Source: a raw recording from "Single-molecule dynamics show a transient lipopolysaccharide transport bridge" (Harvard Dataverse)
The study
Lpt proteins carry LPS from the inner to the outer membrane of bacteria (inferred to be live Escherichia coli). The authors label one subunit at a time (LptA, B, C, D or E) and record single molecules by TIRF, which lights only the side of each cell next to the coverslip. Fast recordings (0.1 s per frame) are for tracking; slower ones are for spot lifetimes.

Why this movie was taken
It is one of many tracking recordings, made to compare cells with and without arabinose induction of an LptC-LptA fusion protein. This one is induced, according to the file name (concentration unknown). Grey spots: fluorescently labelled LptB, the cytoplasmic ATPase of the inner-membrane complex (inferred from strain number; tag and dye unknown). Cell outlines are not shown. No stimulus during the movie. First 150 of 400 frames, 0.10 s apart, 0 to 15.2 s; 30.7 µm spot-rich crop, 0.080 µm per pixel. Lightly smoothed, static background subtracted, fixed contrast (brightest objects saturate), no bleach or drift correction. Spots are diffraction-limited and can vanish by bleaching, blinking or leaving the lit zone; some may be dye on the glass.

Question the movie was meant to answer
How do individual LptB spots behave over time in cells induced to make the LptC-LptA fusion, compared with uninduced cells?

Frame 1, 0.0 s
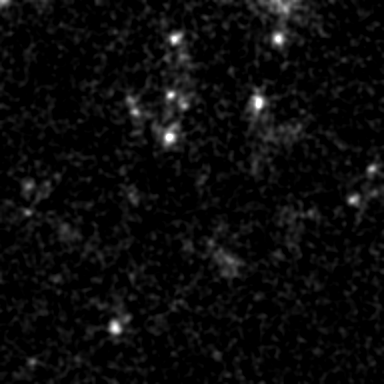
LptB powers LPS export from the cytoplasmic face of the inner membrane. In work on E. coli and related bacteria, two LptB subunits sit beneath LptF and LptG, and their ATP hydrolysis drives LPS out of the membrane and onto LptC. LptA then carries it across the periplasm to LptD and LptE in the outer membrane. A complex joined through this bridge should be held back by the slow outer membrane and the cell wall between, whereas an unbridged LptB2FG complex should diffuse in the inner membrane, and LptB free in the cytoplasm would move too fast to form a sharp spot. LptB motion can therefore report bridge assembly, and the experiment asks whether induced LptC-LptA fusion alters it, perhaps by stabilising bridges or by competing with the native parts.

At the start, roughly a dozen LptB spots stand out, several clustered within a few micrometres, probably in the same or adjacent cells. The sharpest are bright and compact, as expected for molecules that moved little during the exposure, though dye on the glass would look the same. Fainter, cell-sized hazy patches may be mobile or out-of-focus LptB, or autofluorescence. Unequal brightness could reflect one or two labelled subunits per complex. One frame cannot show mobility or a fusion effect.

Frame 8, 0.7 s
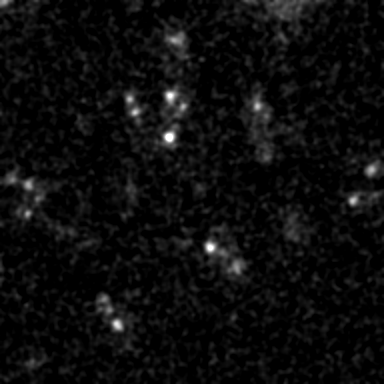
LptB appears to be in at least two states: some molecules are held in place while others keep moving. Several spots in the upper cluster and the pair near the right edge stay within about 0.1 µm of their starting positions for 0.7 s. A membrane protein diffusing at perhaps 0.1-0.2 µm²/s would typically travel 0.5 µm or more, so these LptB molecules are probably in anchored complexes, as a bridge to the outer membrane would produce, although stuck dye remains possible.

The faint cell-sized patches redistribute from frame to frame, which favours mobile LptB blurred by the exposure over fixed autofluorescence. In one such patch a sharp spot stands out at 0.7 s, perhaps an LptB being captured or pausing, or a dye switching back on.

The bright upper-right spot holds still through 0.5 s and is nearly gone at 0.6 s. This abrupt loss fits bleaching or blinking, but release into fast diffusion would look similar. None of this yet isolates a fusion effect.

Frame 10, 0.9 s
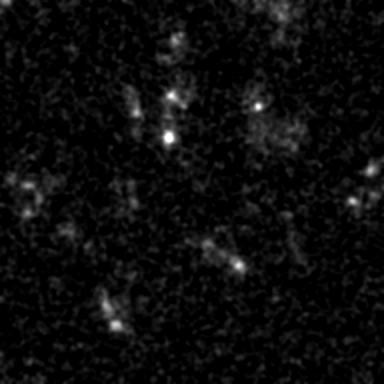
LptB molecules keep exchanging between sharp, slow-looking states and blurred, mobile ones, while the best anchored do not move. In the cell-like patch at lower centre, LptB at one end shifts about 0.3-0.4 µm between 0.7 and 0.8 s, then dims to a haze at 0.9 s. That small step before fading is what an LptB2FG complex coming loose from its bridge might do, but bleaching of a loosely held one is equally possible. At the other end, about 3 µm away, a diffuse signal tightens into a spot by 0.8 s. Both spots coexist then, so this is a separate LptB molecule slowing, or a dye switching on, and not the first one relocating.

The LptB in the upper-right haze has occupied one site since 0 s, varying in sharpness but never leaving while nearby haze redistributes. It therefore looks like an anchored complex, or stuck dye, among mobile LptB, and not a capture. The brightest LptB in the upper cluster still has not moved after 0.9 s, so stable anchoring or dye on the glass remain its best explanations.

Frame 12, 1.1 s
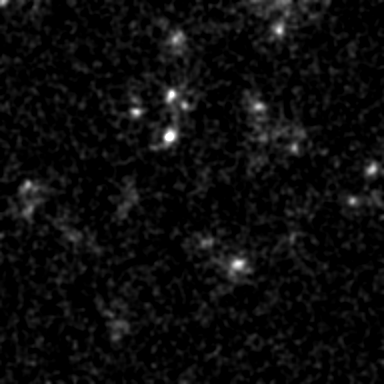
LptB keeps passing between held and fast-moving states, and one earlier candidate capture is holding up. In the lower-centre cell, the LptB that tightened at one end by 0.8 s sharpens further at 1.0 s and stays within about 0.15 µm through 1.1 s, favouring retention in a complex over a passing pause. Beside the upper cluster, a streak about 2 µm long shortens to a compact LptB spot at one end. That LptB has kept its site since 0 s, so a mobile neighbour has left it or gone dark, and no capture is needed. The lower-left LptB does the reverse: it shifts about 0.25 µm, then becomes haze, consistent with release or bleaching.

At the 0.1-0.2 µm²/s I assumed earlier, 0.1 s of motion would blur LptB by only about 0.3 µm, so cell-sized haze probably needs faster LptB, perhaps not bound to LptFG, several molecules together, or defocus.

A sharp spot near the top edge is new at 1.1 s. The brightest cluster LptB remains fixed.

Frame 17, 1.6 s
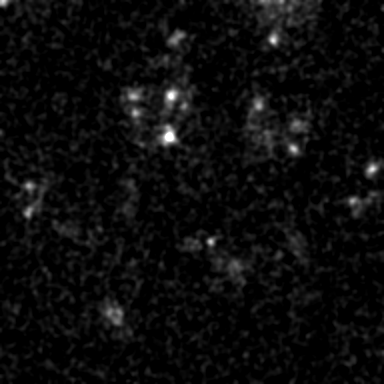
LptB also shows an intermediate behaviour here, resolvable as a spot but not held, as expected for an LptB2FG complex diffusing in the inner membrane without a bridge. The LptB near the top edge moves about 0.9 µm over 0.5 s, blurring and resharpening on the way, and the fainter LptB in the lower-centre cell shifts about 0.6 µm between 1.2 and 1.6 s. Two such tracks would suggest a few tenths of a µm²/s, only roughly.

The other LptB in that cell, my candidate capture, stays put through 1.3 s, then gives way to haze at 1.4 s. Its hold thus lasted only about half a second, through release or bleaching; haze already surrounded it, so what remains does not prove release.

Elsewhere LptB stays confined: the lower LptB in the right-hand hazy patch sharpens within 0.1 µm of its site, and the left-hand cell keeps two about 2 µm apart. The brightest LptB stays fixed while a neighbour briefly elongates its signal.

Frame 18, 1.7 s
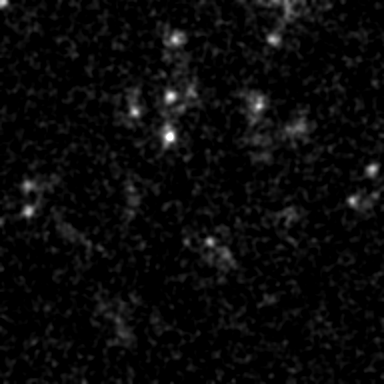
LptB in two places stops being resolvable as a held spot within a single 0.1 s frame, while most of the anchored population does not move. In the right-hand hazy patch, the lower LptB, which had sharpened at its site, is gone at 1.7 s. The haze about 1.7 µm away was already present, so it cannot be assigned to the lost molecule: bleaching, blinking and release into fast diffusion all remain possible. At the left of the upper cluster, one LptB gives way to faint haze while its neighbour, about 1.3 µm away, stays sharp, so the loss is local to that molecule rather than a focus change.

Above the cluster, an elongated LptB signal becomes compact. The LptB there has kept one site since 0 s, so this is probably not a molecule slowing: a weaker neighbour about 0.6 µm away has moved off or gone dark. The lower-left haze thins and spreads over about 2 µm, as mobile LptB would. The left-hand pair, the right-edge LptB and the brightest cluster LptB all hold position.

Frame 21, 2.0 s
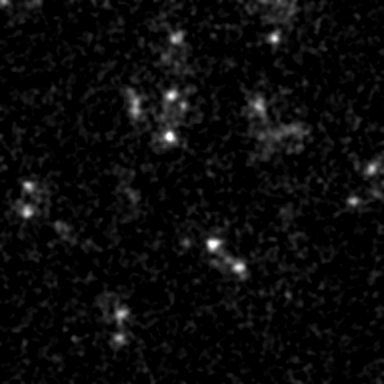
LptB shifts toward its slower, resolvable state in the two lower cells. In the lower-centre cell, a weak LptB spot becomes intense by 1.8-1.9 s while drifting only about 0.3 µm, and a second LptB condenses from haze about 2.8 µm away by 1.9-2.0 s. In the lower-left cell, diffuse signal resolves first into one LptB spot, then by 2.0 s into another about 2 µm from it. The brightest cluster LptB and the right-edge pair keep their places, so a field-wide focus change is unlikely. Mobile LptB probably slowed, perhaps by joining LptFG or a bridge, though entry into the lit zone or dye recovery could look similar, and 0.1-0.2 s is too brief to show retention.

At the left of the upper cluster, a spot reappears at 1.8 s about 1.2 µm from its neighbour. The loss I noted at 1.7 s was therefore probably transient, by blinking or motion, rather than bleaching, unless a different LptB arrived. Haze in the right-hand patch keeps redistributing.

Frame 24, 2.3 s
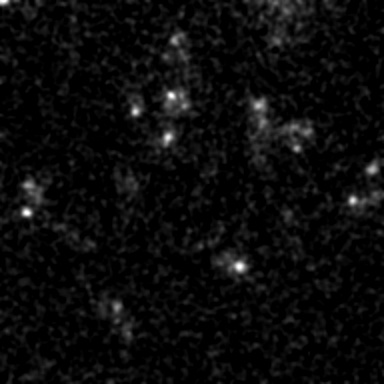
LptB's slow states prove unequal in durability. In the lower-centre cell, the newly condensed LptB at the lower-right end stays within about 0.15 µm from 2.0 to 2.3 s, favouring retention, perhaps in a bridged complex. Its partner, 2.8 µm away, dims in place at 2.2 s and is gone at 2.3 s. Loss without a visible step suggests bleaching, possibly partway through an exposure, but haze between the two sites leaves release possible.

In the lower-left cell, the two LptB spots part ways. The lower one is lost after 2.1 s, so that apparent capture was brief. The upper one stays resolvable while drifting about 0.7 µm by 2.3 s, as an unbridged LptB2FG complex could. The LptB near the top edge drifts about 0.3 µm by 2.2 s, then blurs or dims, as an unanchored one might.

The brightest cluster LptB loses at least a fifth of its signal after 2.1 s while keeping its site. Loss of one of several dyes explains that better than a loosened anchor. The right-edge pair and the lower left-hand LptB remain confined.

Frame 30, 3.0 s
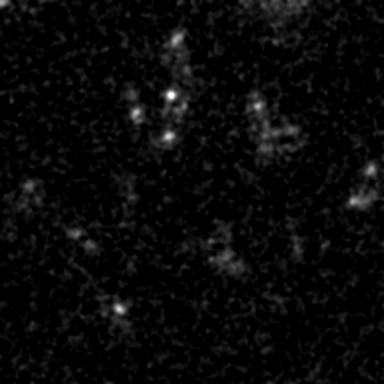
Retention of LptB here is finite: molecules held for most of a second leave the resolvable pool, while the firmest do not move. In the lower-centre cell, the LptB that condensed by 2.0 s stays within about 0.4 µm until 2.7 s, then gives way at 2.8 s to haze spanning roughly 2 µm. The cell's summed fluorescence drops as the spot goes, and the haze is no brighter than it was before this LptB appeared. Bleaching, blinking or departure from the lit zone therefore fits better than release into that haze.

The lower-left LptB keeps its place from 2.4 to 2.7 s, is lost in haze at 2.8-2.9 s, and returns within about 0.1 µm by 3.0 s. Blinking of a held molecule explains this most simply, though recapture at the same site is possible.

In the left-hand cell, the lower long-held LptB dims over several frames, shifts about 0.4 µm and is gone by 3.0 s, perhaps by losing more than one dye or loosening. The main cluster and right-edge LptB remain, so field-wide defocus is unlikely.

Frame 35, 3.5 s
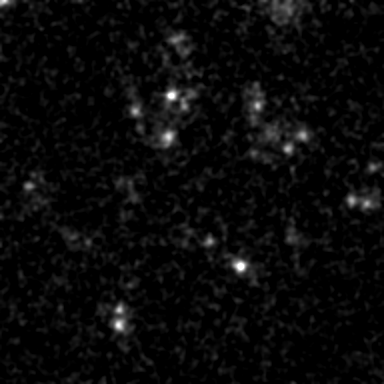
LptB becomes resolvable again in three places. In the lower-left cell, the LptB that returned by 3.0 s holds its place, supporting blinking of a held molecule. A second resolves near it at 3.1 s, drifts about 0.4 µm away and stays put from 3.3 s. At about 1.2 µm apart they must belong to separate complexes, since two LptB in one LptB2FG would appear as a single spot.

In the lower-centre cell, LptB signal flares at the upper end at 3.3 s. By 3.4 s it is weak there, and an intense LptB sits about 3 µm away, at the end where one was lost at 2.8 s. One LptB crossing the cell fits, but only at the speed of a cytoplasmic protein; two LptB appearing in turn would look the same. In the right-hand patch, one LptB stays within about 0.2 µm from 3.2 s.

The right-edge LptB loses about a third of its signal near 3.3 s. Its centre moves 0.15 µm, so the lost dye probably sat in a neighbouring complex. Above the main cluster, the LptB fixed since 0 s dims and blurs from 3.3 s but keeps its site. The cluster LptB stay fixed.

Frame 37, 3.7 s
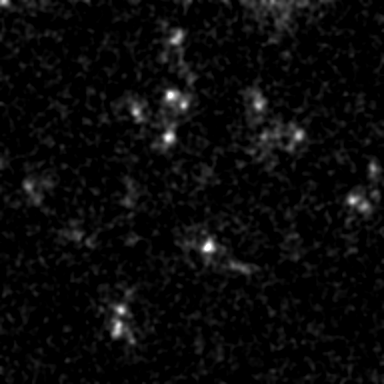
LptB at the two ends of the lower-centre cell swaps brightness. The intense LptB at the lower-right end broadens at 3.6 s, leaving a faint streak about 2 µm long by 3.7 s. Over the same 0.2 s, about 3 µm away, a weak LptB signal rises to equal intensity and settles about 0.5 µm from where it was. The cell's summed fluorescence stays level, so one end gains about what the other loses. One LptB crossing the cell would explain this. An LptB2FG complex in the inner membrane would rarely cover 3 µm in that time, so the molecule would have to be off LptFG; loss of one LptB as another appears remains possible. The streak is no brighter than the haze present before this hold, so it is weak evidence for a released molecule.

Above the main cluster, the LptB held since 0 s sharpens again at 3.6 s, while one LptB in the right-hand patch is lost, by release, blinking or bleaching. The lower-left pair and brightest cluster LptB largely hold position, arguing against a focus change.

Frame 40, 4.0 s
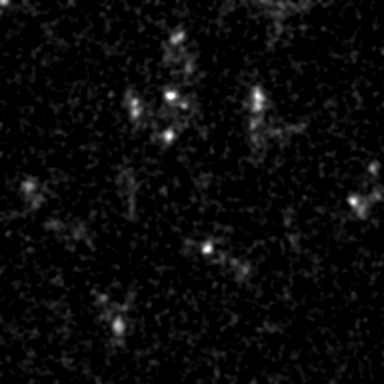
Mobile LptB in the lower-centre cell cannot be traced to the LptB lost at 3.6-3.7 s. Haze at the emptied end broadens at 3.8 s and gathers into a weak, blurred spot by 4.0 s, but it stays no brighter than before that LptB was held, so other mobile molecules can account for it. The LptB at the cell's other end stays within about 0.15 µm, consistent with an anchored complex.

In the right-hand hazy patch, one LptB spreads into a broad patch at 3.8 s, then thins to a weak streak by 4.0 s, suggesting release followed by dispersal, bleaching or exit from the lit zone. Nearby, a second LptB appears about 0.9 µm from one that has been fixed since 0 s, and another about 0.7 µm from the long-held LptB left of the main cluster. Mobile complexes slowing beside anchored ones would explain these doublets, though dyes switching on would look similar.

The lower-left pair loses its upper LptB to haze at 3.8 s; its partner remains near its site, so that hold ended locally.

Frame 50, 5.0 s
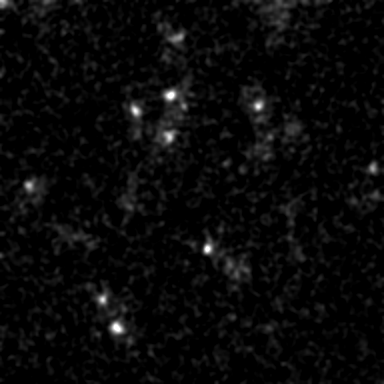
LptB in the lower-centre cell now separates into anchored and mobile molecules side by side. One stays within about 0.1 µm for the full second, as a bridged complex would, while signal over the other end sharpens into an LptB spot about 2 µm away at 4.5 s and is haze again by 4.7 s. That fits a brief pause of a mobile LptB.

The right-hand doublet loses its upper LptB by 4.3 s; the lower, fixed since 0 s, dims at 4.8 s but is sharp at the same site at 5.0 s, favouring blinking of a held molecule. The doublet left of the main cluster resolves into one spot near its lower member, through loss of a molecule or convergence.

At the right edge, one of the long-held LptB loses about 60% of its signal near 4.6 s, and a weaker spot stays at exactly the same site. Two dyes at one place, one of them bleached, would suit an LptB2FG complex with both LptB labelled, while the residual argues against the whole complex being released. In the lower-left cell, signal spreads at 4.2-4.3 s, then two LptB sharpen by 5.0 s.

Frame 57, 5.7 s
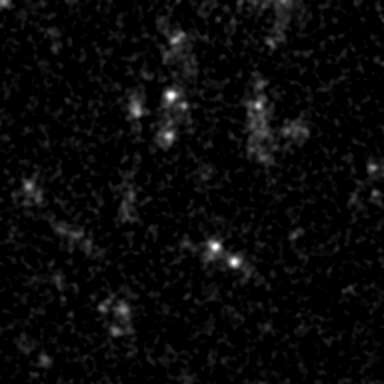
LptB in the lower-centre cell suggests that a hold can loosen without ending. The LptB anchored there keeps its site through 5.3 s, then shifts about 0.6-0.7 µm toward the cell's middle by 5.7 s while staying sharp. A bridged complex drifting with its outer-membrane partner, or one briefly unbridged, could do this, though replacement by another LptB is possible. About 2 µm from it, haze that had persisted since 5.0 s condenses by 5.6-5.7 s into a compact LptB, another possible capture, too recent to judge.

In the lower-left cell, the upper LptB fades at 5.1 s and the lower loses almost half its brightness at 5.2 s. An LptB then appears about 1.7 µm from the lower one and stays within about 0.15 µm, dimming by 5.7 s. It lies within about 0.3 µm of a site held until 3.7 s, so it could be a dye recovering, a recaptured molecule or a different one.

The fixed LptB in the right-hand cell and both main-cluster LptB keep their sites, with brightness changes no larger than their usual frame-to-frame scatter.

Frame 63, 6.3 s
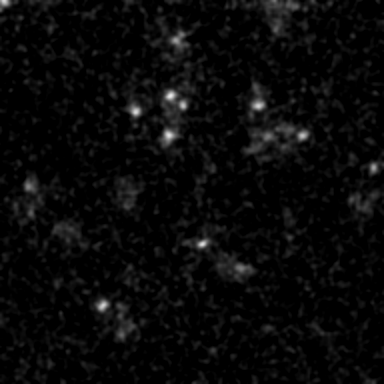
LptB in the lower-centre cell now looks unbridged rather than loosely held. The LptB that had drifted toward mid-cell stays sharp but reverses, moving about 1 µm back toward its end of the cell by 6.3 s, slowly at first and faster after 6.1 s. Outer-membrane proteins in E. coli are usually much more confined, so this weakens my 5.7 s idea of drift with an outer-membrane partner and favours an LptB2FG complex diffusing in the inner membrane. Its neighbour, the new capture candidate, holds within about 0.4 µm through 6.1 s, then fades into haze 2-3 µm long: a hold of about half a second, ended by release or by bleaching that left other mobile LptB visible.

In the lower-left cell, one LptB sharpens by 6.0 s and stays within about 0.3 µm, while signal nearby becomes diffuse. In the right-hand patches, one LptB keeps its site and another condenses from haze by 5.9 s, remaining within about 0.5 µm. The main cluster stays anchored.

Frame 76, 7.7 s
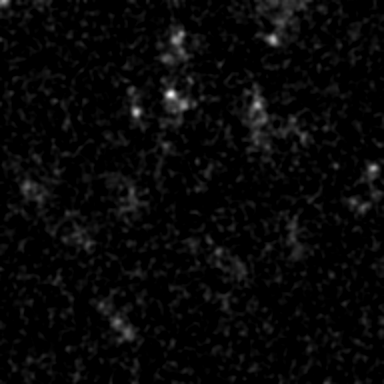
The main cluster loses one of its most firmly held LptB: the lower member, the brightest at the start, has kept its site since 0 s but is gone by 7.7 s, having still been present at 7.4 s. With no brighter haze replacing it, bleaching or blinking is more likely than release, and 7.4 s is only a minimum for that hold. The upper LptB beside it and the right-edge LptB remain, so focus has not shifted.

In the lower-centre cell, the LptB I judged unbridged loses its compact form after 6.3 s, and only faint haze follows. The cell's summed fluorescence falls to less than half its value at 6.1 s. Bleaching, blinking or departure from the lit zone explains that better than LptB merely moving faster within view.

The lower-left cell holds one LptB until about 7.3 s, while another condenses at the far end by 6.5-6.7 s. At 7.2 s three LptB signals are resolved, so several complexes slow together, but they weaken or blur by 7.7 s.

In the right-hand patches, one LptB is lost by 6.7 s, and another sharpens only near 7.2 s, probably a brief pause rather than capture.

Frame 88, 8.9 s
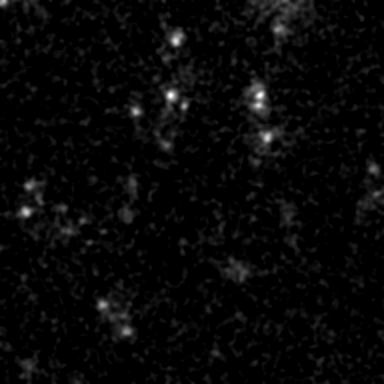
LptB in the right-hand cells shows capture beside an anchored molecule. One LptB, at its site since 0 s, stays within about 0.15 µm throughout, consistent with a bridged complex. A second resolves about 0.9 µm from it by 8.5 s and is as bright by 8.9 s. Below them, haze and streaks up to 2 µm long condense by 8.9 s into another LptB, perhaps mobile molecules slowing, though its retention is untested.

In the lower-centre cell, an intense LptB appears at the upper end at 7.9 s, moves about 0.3 µm by 8.1 s and is gone by 8.2 s. Summed fluorescence dips with it, then partly recovers as an LptB resolves at the far end, about 4 µm away, at 8.4-8.6 s. A fast relocation or a second LptB would both fit.

Near the top edge, LptB occupies two sites roughly 1.1 µm apart, both at once in most frames from 8.1 to 8.7 s, so at least two complexes pause together. At the right edge, the weaker LptB left after the 4.6 s step goes dark near 8.8 s. Two losses at one site support two dyes there. In the lower-left and left-hand cells, LptB pairs resolve by 8.9 s. The upper cluster LptB stays fixed.

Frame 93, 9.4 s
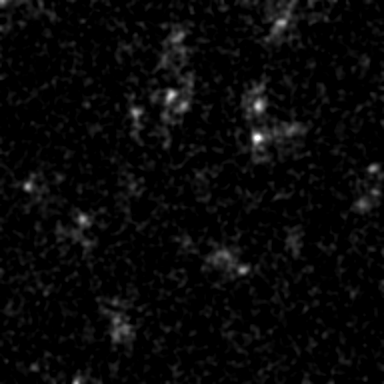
LptB in the right-hand cells moves along its cell while staying mostly resolvable, as an unbridged LptB2FG complex would. The LptB that had just condensed below the doublet sharpens at 9.0 s, is seen weaker about halfway along at 9.1 s, blurs at 9.2 s, and by 9.3-9.4 s is compact again about 0.8-0.9 µm from where it began. The intermediate position makes one moving molecule more likely than loss and replacement, although a nearby streak shows other mobile LptB. Of the doublet above, only the lower site, held since 0 s, stays occupied after both blur at 9.0 s; the upper LptB, resolved for under a second, was probably not firmly bridged.

The lower-left pair also ends in haze. Its upper LptB fades by 9.0 s as another resolves about 1.2 µm away at 9.0-9.2 s. Weak signal persists near the first site, so these are probably different molecules and not one moving. The lower LptB lasts until 9.3 s. Meanwhile, an LptB near the left-hand cell sharpens at 9.0 s and holds within about 0.2 µm, a better capture candidate. The upper cluster LptB remains anchored.

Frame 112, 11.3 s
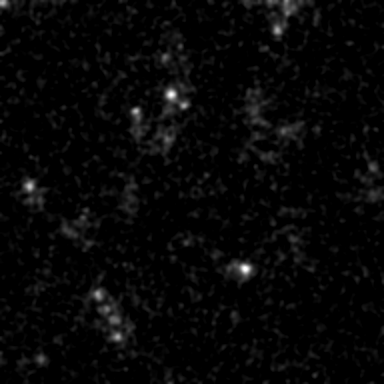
Two of the firmest LptB holds end. Above the main cluster, the LptB fixed since 0 s is lost by 10.5 s. In the right-hand cells, the upper LptB, also at its site since 0 s, vanishes between 11.0 and 11.2 s. Each was lost within about 0.2 s with no brighter haze around it, so bleaching is likelier than release, and holds of over 10 s are minimum values. The lower LptB there is haze by 10.0 s, and the left-hand capture candidate ends by 10.4 s.

In the lower-centre cell, one LptB sits at the lower-right end from 9.4 to 10.1 s, is mostly dark for about half a second, then returns within about 0.3 µm and stays to 11.3 s. The cell's fluorescence dips and recovers with it. A long blink fits best, though a trip out of the lit zone and recapture is possible. A similar return occurs in the main cluster, where LptB reappears at 11.0 s within about 0.2 µm of the site empty since 7.4 s.

In the lower-left cell, one LptB holds from 10.0 to 11.2 s, and up to four LptB signals line up over about 3.7 µm at 11.3 s, although peaks within haze could mimic some. Near the top edge, LptB drifts about 0.5 µm, then stays within about 0.4 µm from 10.0 s. The upper cluster LptB remains fixed, arguing against defocus.

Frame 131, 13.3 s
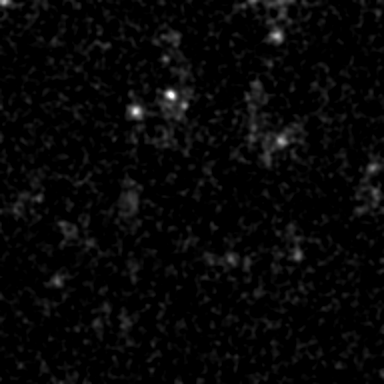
Most LptB outside the cluster goes dark or stops being resolvable. In the lower-centre cell, the renewed hold survives to 11.7 s, then becomes haze by 11.9 s and a streak roughly 4 µm long by 12.2 s. The cell's fluorescence falls by about one LptB's worth, and the haze is no brighter than during the dark gap near 10.4 s. Bleaching, blinking or exit from the lit zone therefore fits best, and the streak probably shows other mobile LptB. A weaker LptB appears within about 0.3 µm of the lost site at 13.0 s, but by 13.3 s the clearest spot is over 1 µm away, so no firm hold resumed.

The left-hand LptB that had been fixed since 0 s is lost just after 12.0 s within about 0.1 s, leaving no added haze, so bleaching is likely. The lower-left line-up shrinks: two or three LptB remain at 11.6 s, and only the upper one is still near its site until about 12.4 s, before blurred signal follows. Near the top edge, an LptB resolves at 12.9 s and drifts about 0.6 µm by 13.3 s. In the right-hand cells, haze persists until an LptB sharpens at 13.3 s.

The main cluster's upper LptB and the LptB to its left stay fixed, so defocus is unlikely.

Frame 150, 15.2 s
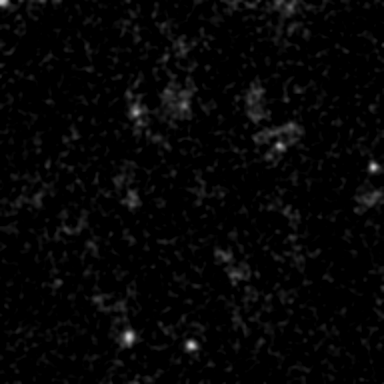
One of the longest holds of the movie ends: the upper cluster LptB, fixed since 0 s, vanishes within 0.1 s just after 13.7 s, with only weak flickers at its site by 15.2 s. Its dimmer partner, less than 1.5 µm away, the LptB to the left and the right-edge LptB still keep the sites they had at 0 s, so the loss is local. Bleaching is likeliest, because the drop is a single step and no new haze matches the lost brightness, though release cannot be excluded. All these durations give only minimum holds.

In the lower-left cell, mobile LptB spreads along 3-4 µm, then one LptB stays within about 0.3 µm at the upper end from 14.6 to 15.1 s. An intense LptB resolves at the lower end by 15.1-15.2 s, as the first is lost. Both are visible at 15.1 s, so two molecules are likelier than one relocating. An LptB in the right-hand cells is lost by 13.6 s; one sharpens nearby at 14.6 s and again at 15.2 s, at the same site, favouring blinking or recapture.

Farther down, a spot appears at 14.0 s where no cell-like haze was ever seen and stays within about 0.05 µm, so dye landing on glass is likelier than anchored LptB. The lower-centre cell shows only mobile signal.

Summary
LptB drives LPS export from beneath LptFG. Bridging to the outer membrane should hold it nearly still: in E. coli, another inner-membrane protein, TolA, took on outer-membrane mobility once a colicin bridged it there (PMC5852019). LptB2FG without a bridge should diffuse in the inner membrane, and LptB off the membrane should move faster still.

All three behaviours appear plausible here. Many LptB keep one site from 0 s, with about 0.05-0.1 µm scatter: the lower cluster LptB to 7.4 s, one above the cluster to about 10.4 s, one in the right-hand cells to 11.0 s, a left-hand one to 12.0 s and the upper cluster LptB to 13.7 s. Others, left of the cluster, beside it and at the right edge, last all 15.2 s. Their losses are mostly abrupt, without added haze, so bleaching is likeliest. Other LptB move while resolvable, as near the top edge (1.1-1.6 s), in the lower-centre cell (5.3-6.3 s) and in the right-hand cells (9.0-9.4 s). Elsewhere LptB is held for half a second to about two seconds. By 15.2 s fewer sharp LptB remain, while haze persists.

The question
Partly. In these induced cells, LptB is heterogeneous: some molecules are confined for over 10 s, some drift by 0.5-1 µm, and some are blurred within one exposure. Long-lived confinement is therefore possible with the fusion induced. Exchange between states is less certain. When holds in the lower-centre cell end at 2.8, 10.2 and 11.8 s, its fluorescence drops and its haze does not grow, so bleaching, blinking or exit from the lit zone fits better than visible release.

The comparison is not settled. Two uninduced recordings of the same set also show LptB fixed for all 15 s. Among spots tracked for at least half a second, the share moving slower than about 0.03 µm²/s was 66% and 81% there, against 51% here and 73% and 92% in two other induced recordings. Fields vary as much within a condition as between them. Dye on the glass adds to this: in an induced recording with cell outlines, 5 of 16 sites occupied for over about 4 s lay outside the cells. Fusion level is unknown, and effects on the bound fraction or lifetime need many tracks inside cells.

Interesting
First, LptB brightness in the lower-centre cell moves about 3 µm from end to end at 3.3-3.4 and back at 3.6-3.7 s. During the second swap the summed fluorescence stays level. LptB free of LptFG could cross that fast; I am unsure, since two molecules could switch by coincidence. Exposures of 5-10 ms and an LptB mutant unable to bind LptFG would test this.

Second, LptB reappears near earlier sites, as in the lower-left cell by 3.0 s, the lower-centre cell at 10.7 s and the main cluster at 11.0 s. Blinking is likeliest, but a persistent outer-membrane partner could recapture LptB. Two-colour imaging with LptD, plus dye-blinking controls in fixed cells, would separate these. Confidence in recapture is low.

Third, one right-edge LptB site darkens in two steps, at 4.6 and 8.8 s, without moving, as two labelled LptB in one LptB2FG would; confidence is moderate to low, because the steps are unequal. Other holds last from half a second to the whole movie, perhaps partial and complete bridges, or bridges with and without fusion. Varying laser power and frame interval, using ATPase-dead LptB, depleting LptA and titrating arabinose would test it.

